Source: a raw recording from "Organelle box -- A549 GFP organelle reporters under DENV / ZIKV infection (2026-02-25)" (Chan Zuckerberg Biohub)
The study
Live A549 human lung adenocarcinoma cells, each well carrying one GFP-tagged organelle marker, were imaged in 3D every 6 h on a spinning-disk confocal in four conditions: two uninfected wells, one Dengue-virus well and one Zika-virus well. For this marker there are 18 uninfected, 9 Dengue and 9 Zika fields; fields of one well may overlap and are not independent replicates.

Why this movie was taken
It is one field of uninfected control well A1, collected for comparison with the infected wells, and was not chosen for what it shows. Left panel: GFP-tagged EDC4, a marker for P-bodies, as the archive's maximum projection, which may not span the whole cell depth; reduced in size, gamma 0.7, fixed contrast, brightest parts can saturate. Right panel: label-free phase reconstructed from brightfield, one plane of the same field. 0.352 µm per pixel. Only 4 frames, at 0, 6, 12 and 18 h after the first frame; cells can move, divide or detach unseen between them. No correction for bleaching, drift or focus was added. Machine-predicted nucleus and membrane channels are not shown.

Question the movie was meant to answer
Without virus, how are the EDC4 signal and the cells' number, shape and arrangement at each time point, and does anything change over 18 h?

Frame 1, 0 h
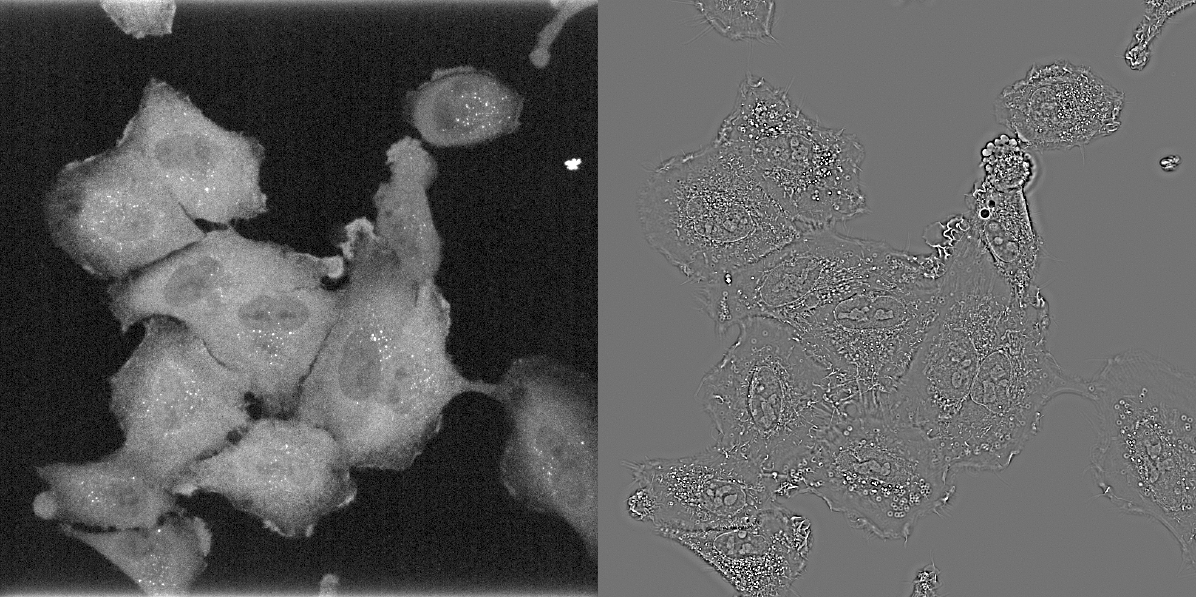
These A549 cells, epithelial cells from a lung adenocarcinoma, carry GFP-tagged EDC4, a scaffold of the mRNA decapping machinery. In other work, EDC4 links the decapping enzyme DCP2 to its activator DCP1 before XRN1 degrades the uncapped mRNA. EDC4 also helps build P-bodies, condensates of untranslated mRNA and decay factors that exchange with a soluble pool. P-bodies respond to stress and translation, and flaviviruses can disrupt them, so these virus-free cells set the baseline for the Dengue and Zika wells.

At this first time point EDC4 occupies both pools: most signal is diffuse in the cytoplasm, and most cells also hold small bright puncta, consistent with P-bodies, often clustered beside the nucleus. Number and brightness vary between cells, and the projection may miss some. Nuclei are dimmer, with nucleoli darker still in several, so the tagged protein is mainly cytoplasmic.

About fourteen cells are at least partly in view, most joined in a loose, flat island with open space around it. Ruffled margins suggest active edges, and a thin process joins the island to a neighbour. One narrow cell ends in a cluster of round, vesicle-like blebs, possibly retracting or stressed. No cell is clearly in mitosis.

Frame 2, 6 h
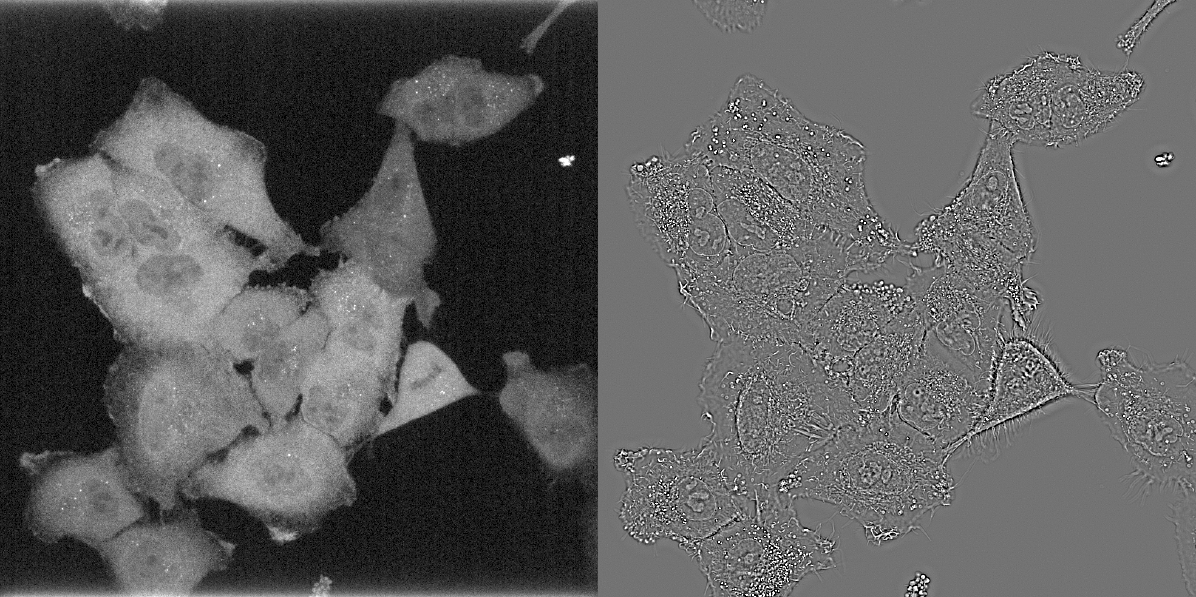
The population is growing and rearranging, much as unstressed epithelial cells would. About 13 or 14 nuclei were in view at 0 h and about 17 now, with close pairs where one nucleus stood before: in the upper right cell, the left of the island and its centre. Most are probably daughters of unseen divisions, though migration also reshuffles cells. A bright triangular cell fringed with retraction fibres has appeared between the island and its right-hand neighbour. It shows no nuclear outline, and its mostly even EDC4 is crossed by a dark bar about 12 µm long, which probably marks a metaphase plate seen edge-on, although the cell is not rounded.

The main change in EDC4 is a loss of bright puncta across the field, from about 130 to about 55 by one fixed threshold, most strongly at the left, although clusters persist in the centre and right. Diffuse signal has not fallen, so bleaching alone is unlikely. In other human cells P-bodies disassemble before division, re-form late in cytokinesis and multiply through S phase (PMC3534667), so recent divisions might contribute, as might a different focal depth. Yet the triangular cell still holds a bright punctum or two beside the bar, so any dissolution there is incomplete.

The narrow blebbing cell, if it is the spread one now in its place, has recovered, arguing against death.

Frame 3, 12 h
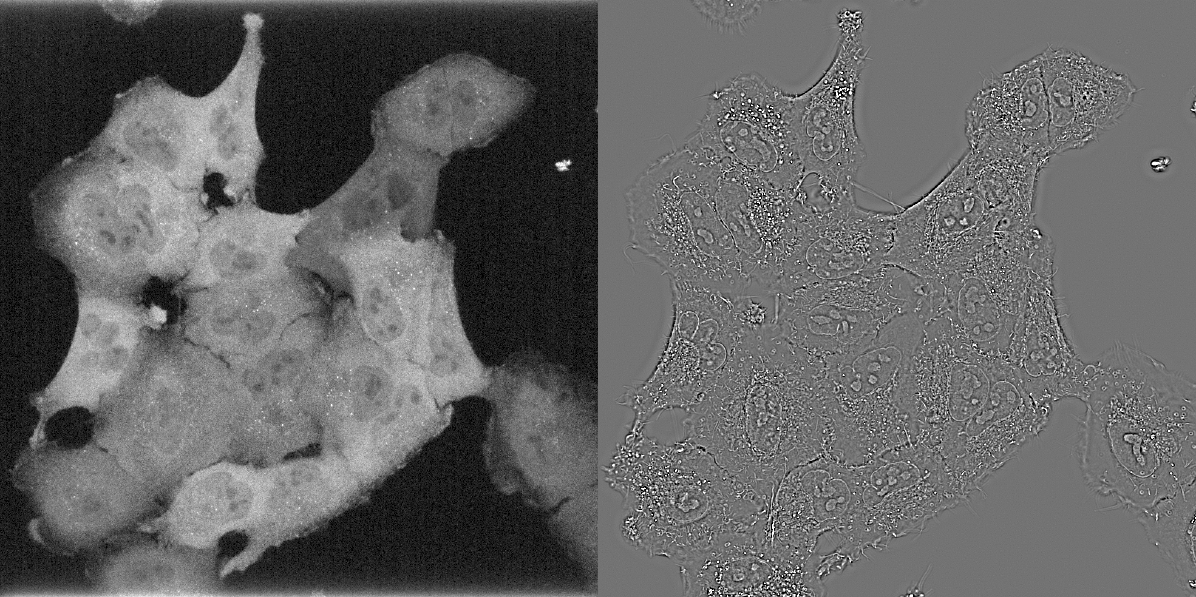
The island is growing and closing into a more continuous sheet, with about 22 nuclei now against about 17 at 6 h and roughly a quarter more of the field covered by cells. Division remains the likeliest source: the lower cell that had one nucleus is replaced by two neighbours, the dim narrow cell now holds two nuclei where it had one, and the upper-right pair now has a clear boundary between its nuclei, supporting the earlier reading that they were daughters. One bright cell at the left has a strongly lobed or fragmented nucleus, possibly after faulty chromosome segregation. The large gaps near the island's centre have mostly closed, probably by spreading and new junctions, while smaller gaps have opened at the left. Smooth, concave outer edges suggest cells pulling on shared contacts. A stretched cell at the top ends in a blebbed tip, but its cause is unclear.

The triangular cell is no longer recognisable; several cells occupy its place, which fits a division but cannot confirm one.

Bright EDC4 puncta have not recovered: about 50 remain, shared among more cells, in clusters in the centre and right and in a small group beside the paired nuclei at the left. Diffuse cytoplasmic EDC4 remains as strong as before, so the scarcity is not simply a loss of tagged protein.

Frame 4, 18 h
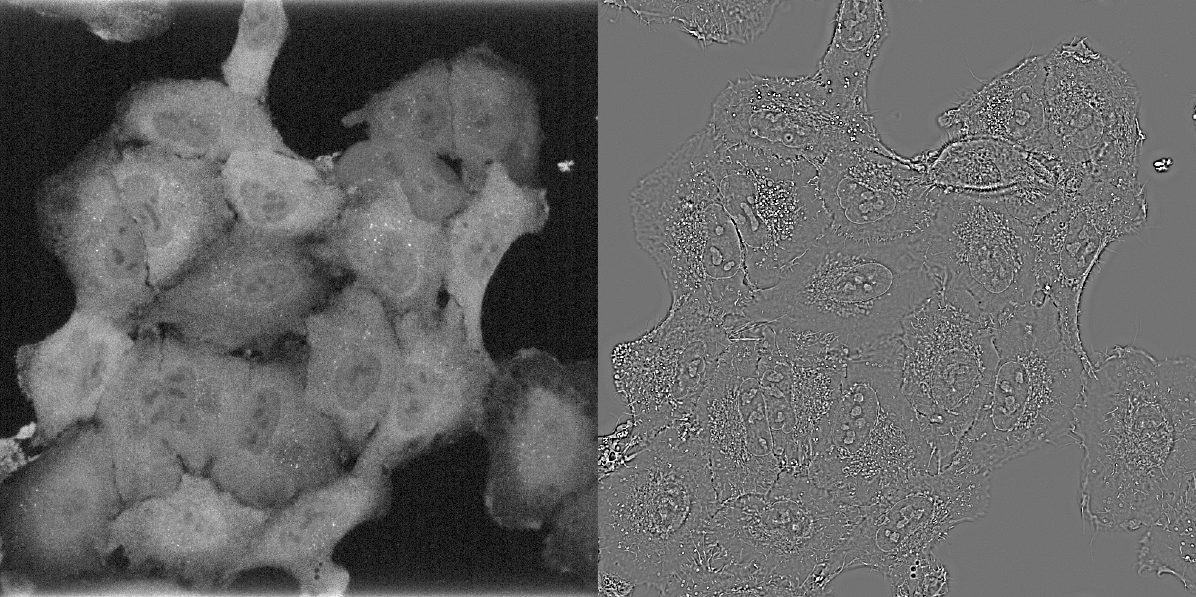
The island is consolidating: its left-hand gaps have closed, probably as neighbours spread and formed new contacts, although thin seams remain near the centre. About 22 nuclei are in view, as at 12 h, yet division has probably continued. The large flat cell at the left of centre, which held one nucleus in all three earlier frames, is replaced by two nuclei pressed side by side, most likely new daughters; cells crossing the field's edges could offset the gain. A distinct boundary now also separates the paired nuclei at the upper left. Taut, concave margins persist. A lens-shaped cell at the upper right is bordered by strong phase fringes, suggesting thick or overlapping edges as neighbours crowd it, not clear mitotic rounding. The stretched top cell, if the same one, has moved its nucleus and body outward, so its blebbed tip probably did not signal death.

EDC4 still forms bright puncta, notably beside one nucleus in the right-centre cell, while many others show few. Diffuse signal is about a fifth weaker as the same number of nuclei shares about a fifth more cell area, so thinning by spreading could explain it, though bleaching or focus could too. Across 18 h, this virus-free baseline therefore combines population growth with a lasting fall in bright puncta, to about a third of the starting number, most of it within the first 6 h; some P-body-like puncta persist throughout.

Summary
EDC4 is a scaffold of the mRNA decapping machinery. In other work it links DCP2 to its activator DCP1 and exchanges between the cytosol and P-bodies. In these virus-free A549 cells both pools were present at every time point: strong diffuse cytoplasmic signal, mostly dimmer nuclei with nucleoli often darker still, and puncta consistent with P-bodies.

At 0 h about 13 or 14 nuclei lay mostly in a loose island, and bright puncta were common, often beside nuclei. By 6 h about 17 nuclei were in view, several in close pairs that probably came from unseen divisions, while bright puncta had fallen from about 130 to about 55 although diffuse EDC4 had not. By 12 h the island held most of about 22 nuclei, its central gaps had mostly closed, and bright puncta stayed at about 50. At 18 h the count was again about 22, although a new pair of nuclei in a formerly single-nucleus flat cell suggests that division continued. The cells formed a broader, nearly continuous sheet, with diffuse EDC4 about a fifth weaker and about 45 bright puncta, concentrated in a few cells.

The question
Largely answered for this field. Without virus, EDC4 stayed mainly cytoplasmic and some puncta persisted in all four frames, but bright puncta did not hold steady: their number fell to about a third, mostly within 6 h, while cells multiplied. Three other uninfected fields, from both wells, also lost bright-puncta density over 18 h, and so did the one Dengue field examined, so a fall in puncta over time cannot by itself be read as an effect of virus. Nuclei in view rose from about 13–14 to about 22 between 0 and 12 h. Cell-covered area rose from about 43% to 66% of the field, nearly all after 6 h, as a gapped island became a more continuous sheet (compare 0 with 12 and 18 h). No widespread death appeared.

Divisions are inferred, because none was followed through. The puncta counts use one fixed brightness threshold, so small or dim P-bodies are missed, and focus, projection depth or bleaching could alter what is detected. Spreading may explain the weaker diffuse signal at 18 h. One field cannot establish the well's behaviour or a contrast with infection.

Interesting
1. The bright triangular cell at 6 h had mostly even EDC4, no nuclear outline and a dark central bar about 12 µm long, with a bright punctum or two still beside it. It is probably a metaphase cell held flat by strong adhesion, with P-bodies only partly dissolved. In other human cells P-bodies disassemble before division (PMC3534667). Confidence is moderate for mitosis, low for P-body dissolution. Imaging every few minutes with a DNA dye and a second P-body marker such as DCP1A would test this.

2. Bright puncta fell early while diffuse EDC4 held, and those left differed among neighbours sharing the same medium, often clustering beside nuclei. Recovery from handling stress, more cells in early G1, translation or focus could explain the fall; microtubule-based positioning could explain the clusters. The fall and the variation are clear, their causes unknown. Tracking cells with a cell-cycle reporter and full-depth stacks, and testing nocodazole or cycloheximide, would separate these ideas.

3. The upper-right pair had two nuclei without a clear boundary at 6 h, then a visible boundary and similar, relatively dim EDC4 at 12 and 18 h. Sister cells may inherit similar expression. Division is likely, inheritance only a guess. Lineage tracking could compare sisters with unrelated neighbours, correcting for cell thickness.

